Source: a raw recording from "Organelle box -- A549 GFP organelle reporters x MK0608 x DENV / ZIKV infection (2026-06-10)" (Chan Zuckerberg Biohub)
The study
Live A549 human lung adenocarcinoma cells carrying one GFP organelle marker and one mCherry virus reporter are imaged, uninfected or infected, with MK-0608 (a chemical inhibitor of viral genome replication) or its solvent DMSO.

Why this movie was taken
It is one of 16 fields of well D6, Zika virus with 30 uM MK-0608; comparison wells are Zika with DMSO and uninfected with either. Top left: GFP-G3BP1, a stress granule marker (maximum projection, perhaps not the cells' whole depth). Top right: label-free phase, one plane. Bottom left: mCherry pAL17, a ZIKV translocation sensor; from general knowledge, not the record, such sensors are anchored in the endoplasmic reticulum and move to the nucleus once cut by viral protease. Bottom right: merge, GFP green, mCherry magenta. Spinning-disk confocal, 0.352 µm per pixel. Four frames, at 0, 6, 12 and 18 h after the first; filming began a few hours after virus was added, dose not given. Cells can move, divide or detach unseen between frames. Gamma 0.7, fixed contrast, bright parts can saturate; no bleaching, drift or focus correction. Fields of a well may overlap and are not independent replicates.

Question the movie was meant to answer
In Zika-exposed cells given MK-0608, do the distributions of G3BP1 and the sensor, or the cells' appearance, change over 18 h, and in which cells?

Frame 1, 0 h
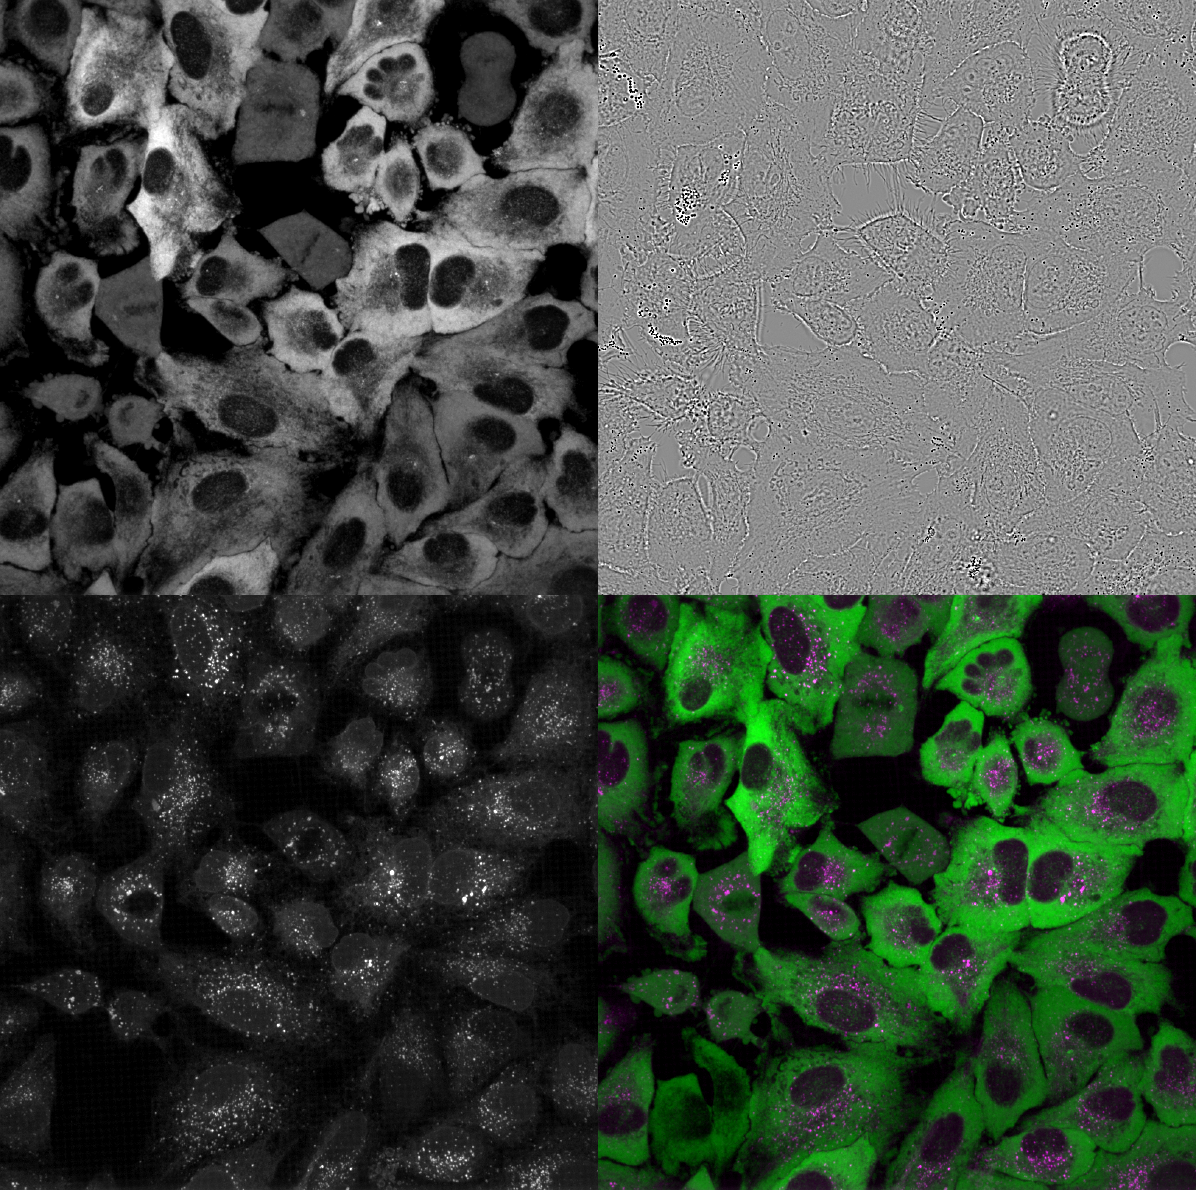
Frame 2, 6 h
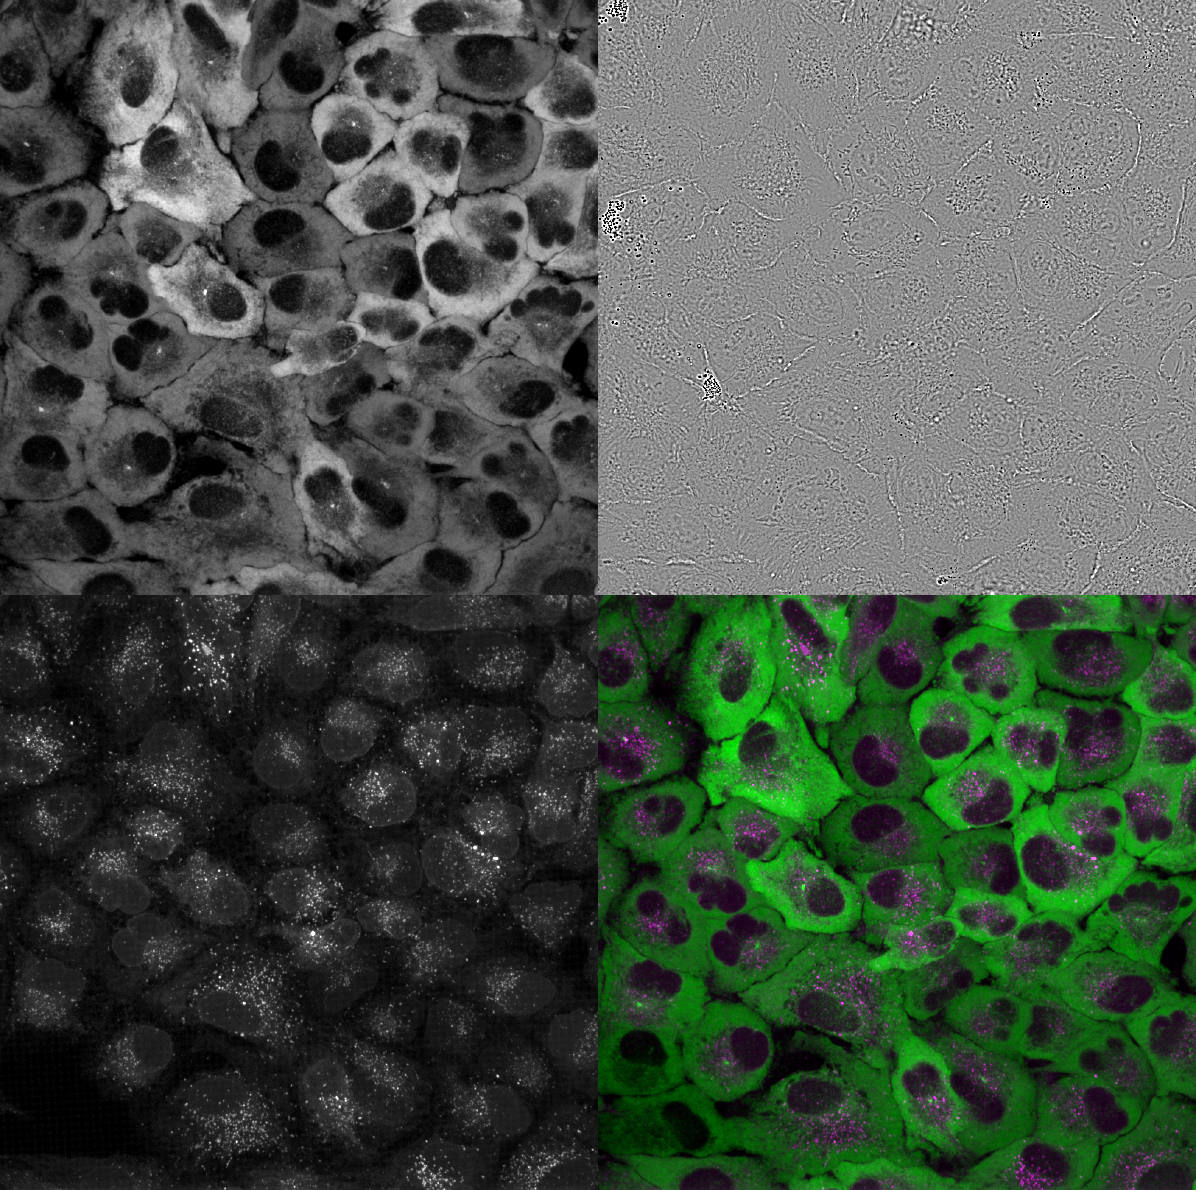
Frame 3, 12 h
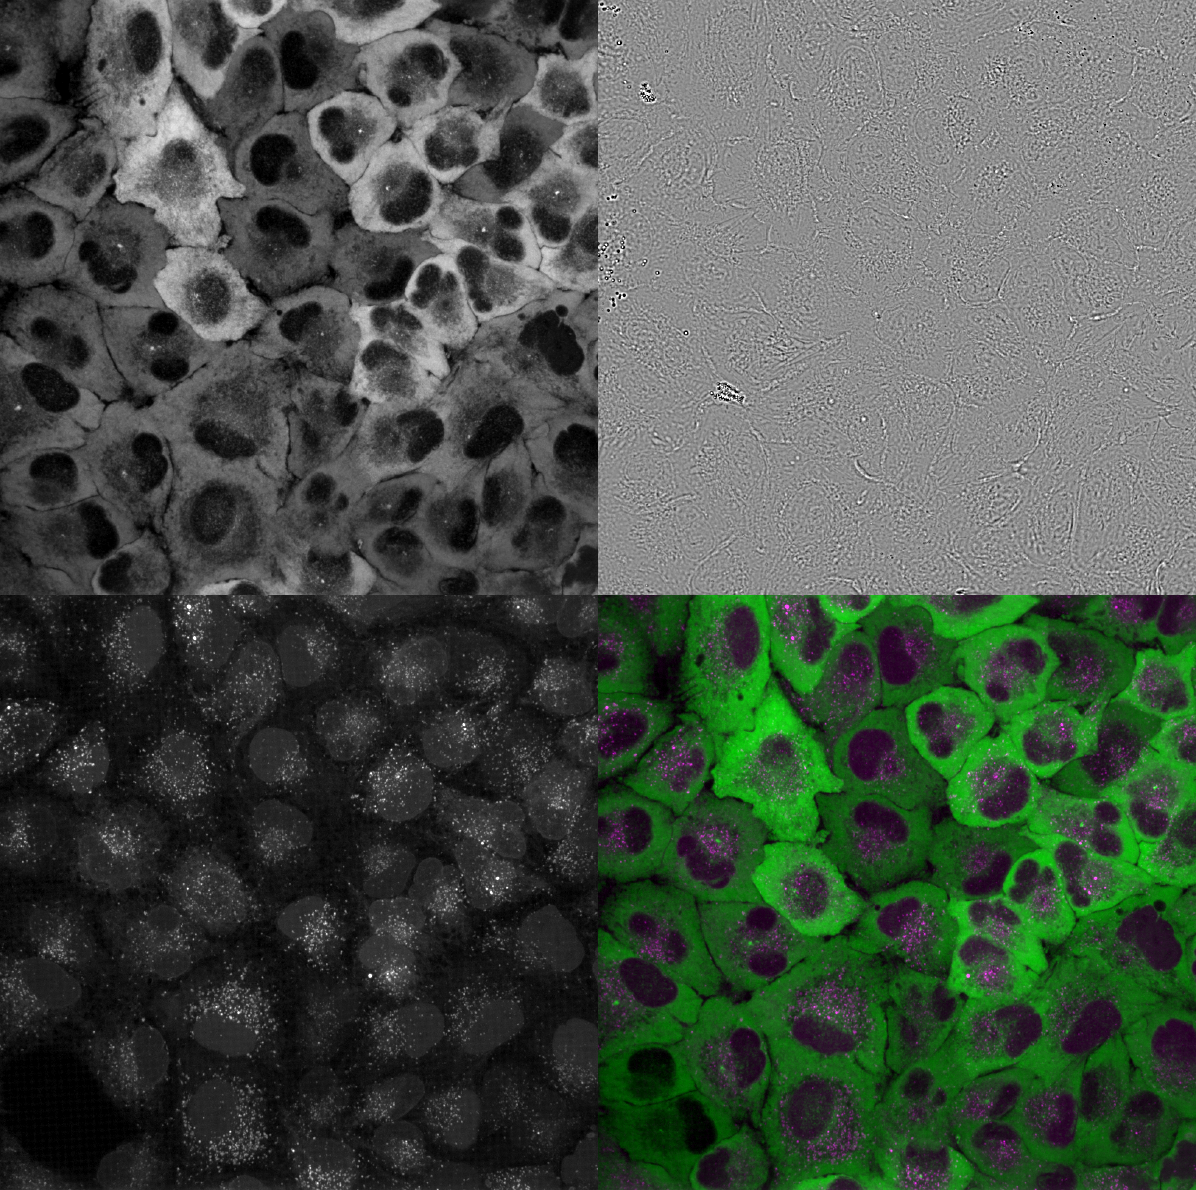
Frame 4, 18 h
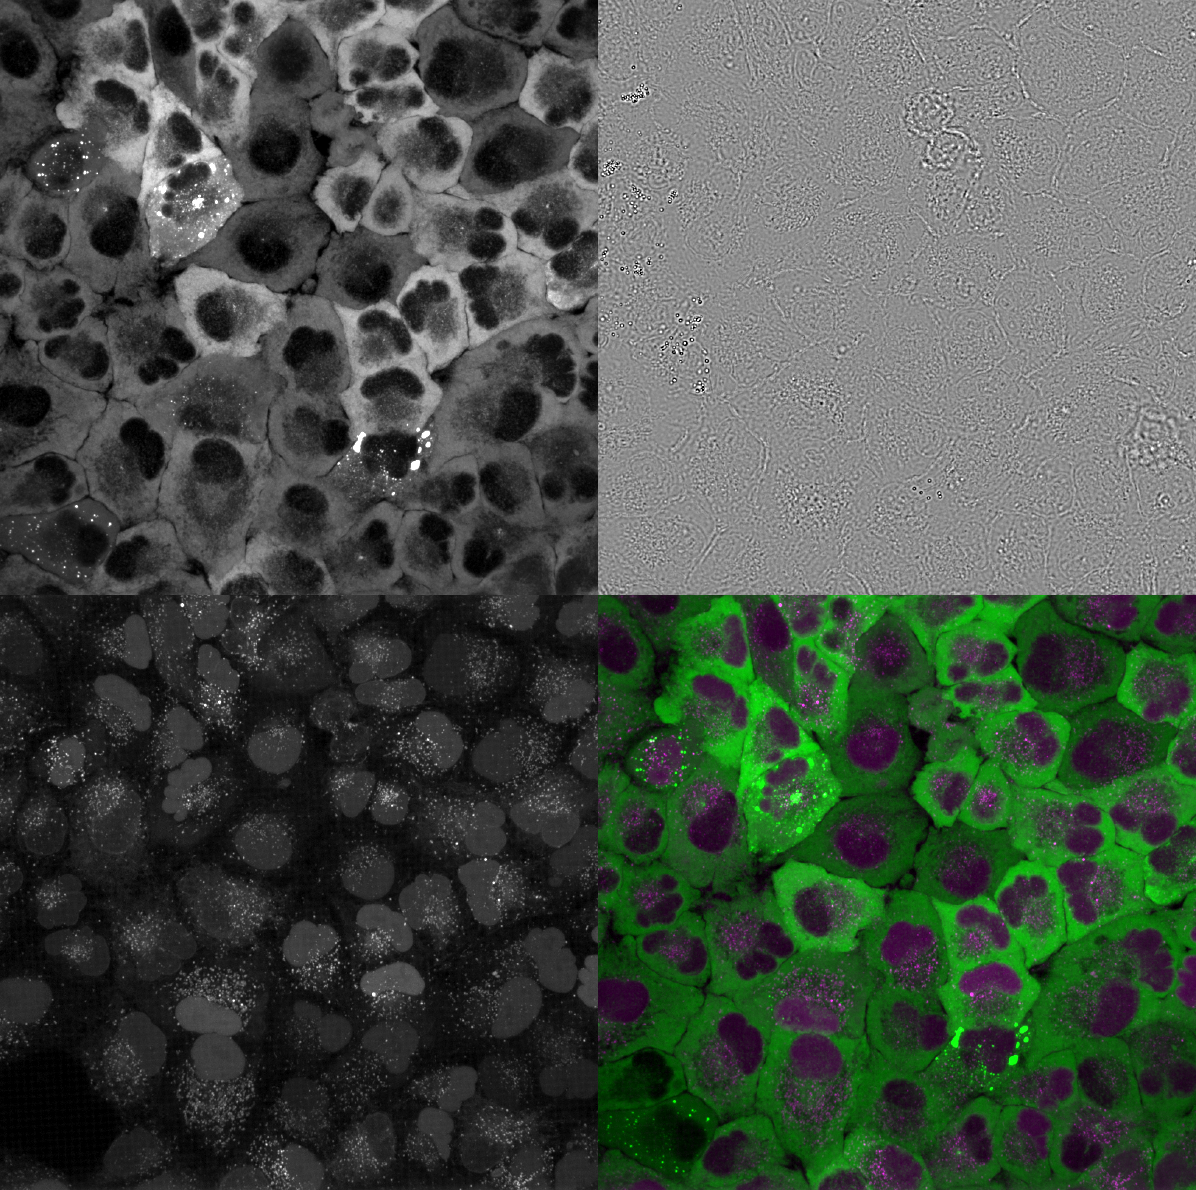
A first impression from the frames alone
G3BP1 granules and nuclear sensor are largely uncoupled, possibly opposed, cell by cell. By 18 h two infection-linked responses appear, but they overlap poorly. Most nuclei carry sensor while only about five cells hold multiple G3BP1 foci. The brightest nucleus measured has no granules, and the cell with the largest bodies has a dim nucleus. Possible causes include different infection stages, viral suppression of granules where viral protein is abundant, translation arrest in granular cells that limits protease or sensor synthesis, or poor nuclear import during stress. One finely granular cell does have a bright nucleus, so the two responses are not mutually exclusive.

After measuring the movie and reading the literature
Granules and virus sensor overlap loosely, not oppositely
In five Zika-exposed fields, G3BP1 clumps were found in 22 of the 71 cells with the brightest sensor in the nucleus but only 6 of the 74 dimmest, so the two signals overlap incompletely but do not oppose each other.

What was not tested comes first: no stain for virus, dsRNA or stress signalling exists here, frames are 6 h apart, and each condition is one well. Cause and order are inferred.

Zika-exposed A549 cells under MK-0608 show two late changes: sensor fills nuclei, and a few cells gather G3BP1 into granules. The first reader saw poor overlap and suspected opposition. The incomplete overlap is real; the opposition is not supported.

In the main field at 18 h the brightest nucleus has no granules and the cell with the largest bodies has a modest nucleus, as stated. But three of five granular cells are in the top eight of 61 nuclei, and another carries no sensor and cannot be scored. Two more sensor-free granular cells lie in D6_12: a dark nucleus need not mean low protease.

Over five infected fields, granules occur in 22 of 71 units of the brightest quarter, 36 of 142 of the middle and 6 of 74 of the dimmest (p about 1e-4, fields kept separate). The link is weak: 49 of 71 bright units have no granules, 16 of 64 granular units fall below the non-granular median, D6_12 shows none in nuclear intensity, and correction for total sensor leaves p 0.03 with drug and 0.09 with DMSO. Among granular cells, granule area does not follow sensor. Thicker or rounded cells in projection could add to the association. I left out at least one bright, apparently non-granular nucleus as badly segmented, which favours my sign.

The best reading is a common cause, infection, with a second, variable step for granules. At 12 h the main field has no clear multi-granule cell, yet its share of filled nuclei is only slightly above uninfected, so 'sensor first' is suggestive only. Drug fields have fewer granular cells than DMSO, but sensor entry is also slower and its bright tail lower, so a general delay fits as well as a selective effect.

Granular cells show more G3BP1 signal over the nucleus. RNase L activation does this in A549 and makes small round G3BP1 bodies, so some may be RNase L-dependent bodies; projection could imitate it, and this is untested.

The record reports no analysis. The nearest opened paper shows RNase L active in only some dengue-infected A549 cells while NS3 is made; granules in a minority of Zika-infected Huh7 cells are also known. What is left is the live pairing with a Zika sensor. Labels were by eye and p values describe cells, not replicates.

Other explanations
1. Sensor expression or cell thickness drives part of the association. For: total sensor is also higher in granular cells (rank 0.60, p 0.0003); rounded cells would brighten in both channels; correction for total leaves p 0.03 (drug), 0.09 (DMSO). Against being all: pooled N/C p 0.006. Contributory about 70%; whole cause about 20%.
2. Missing sensor causes some apparent uncoupling. Seen: 10 sensor-negative cells in drug fields, 3 granular (main 72; D6_12 37, 50). Certain for those three, not general.
3. Viral protein suppresses granules (true opposition). For: brightest nuclei in main and D6_12 non-granular; C6_7 peaks in the second quarter; published suppression of arsenite granules. Against: quarter counts. About 8%.
4. Translation arrest or mRNA loss lowers sensor in granular cells. Could explain cell 62; total sensor is not lower overall. About 10% as a main cause.
5. Poor nuclear import in granular cells: N/C is higher, not lower. About 3%.
6. Artefact making the granules (saturation, drift, gamma): under 5%; uninfected fields lack them.

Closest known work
Nearest: PMC8177694 (opened, passages): in DENV-infected A549, RNase L is activated in most but not all infected cells while NS3 is still made. Same: cell line, related virus, viral protein and dsRNA response split cell by cell. Differs: fixed, DENV, mRNA and NS3 stains, no G3BP1-versus-sensor plot in passages read. Left as new: only the live pairing with a Zika sensor under MK-0608.
PMC6613768 (opened, passages): about 10% of ZIKV-infected Huh7 cells have TIA-1 granules (1-25% over markers). Same: minority of infected cells. Differs: Huh7, fixed, no protease measure.
PMC9651596 (opened, passages): RNase L activation moves G3BP1 into A549 nuclei after poly(I:C); PABPC1 in DENV. Differs: not Zika, not live.
PMC7008361 (opened, passages): small round G3BP1 RNase L-dependent bodies after dsRNA. Differs: no Zika sensor.
PMC13497286 (opened, passages): SFV and MHV granules, not Zika.
PMC9640912 (abstract): live DENV protease reporter of the ER; no G3BP1 in abstract.
PMC7307175 (abstract): RNase L products induce PKR-dependent stress granules.

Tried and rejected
Opposition: sign is positive or null in every field. Graded link inside granular cells: none. Lower total sensor or lower N/C in granular cells: not seen. Dimmer cytoplasmic GFP in granular cells: not significant (p 0.40, 0.13). Nuclear lobing as a Zika sign: also in uninfected fields. Automatic spot counts as granule score: hundreds of false spots per uninfected field, so labels were by eye. The bright-GFP area in the rho values and time course shares that fault and is rough. Projection or processing: GFP is a maximum projection, which can lay granules or haze over nuclei and inflate nuclear GFP; whether mCherry is projected is not stated, and puncta over nuclei may inflate nuclear sensor despite the opening filter. Gamma was inverted; GFP granules saturate. None of these would create granules only in infected fields, but cell rounding plus projection could contribute to the positive association.

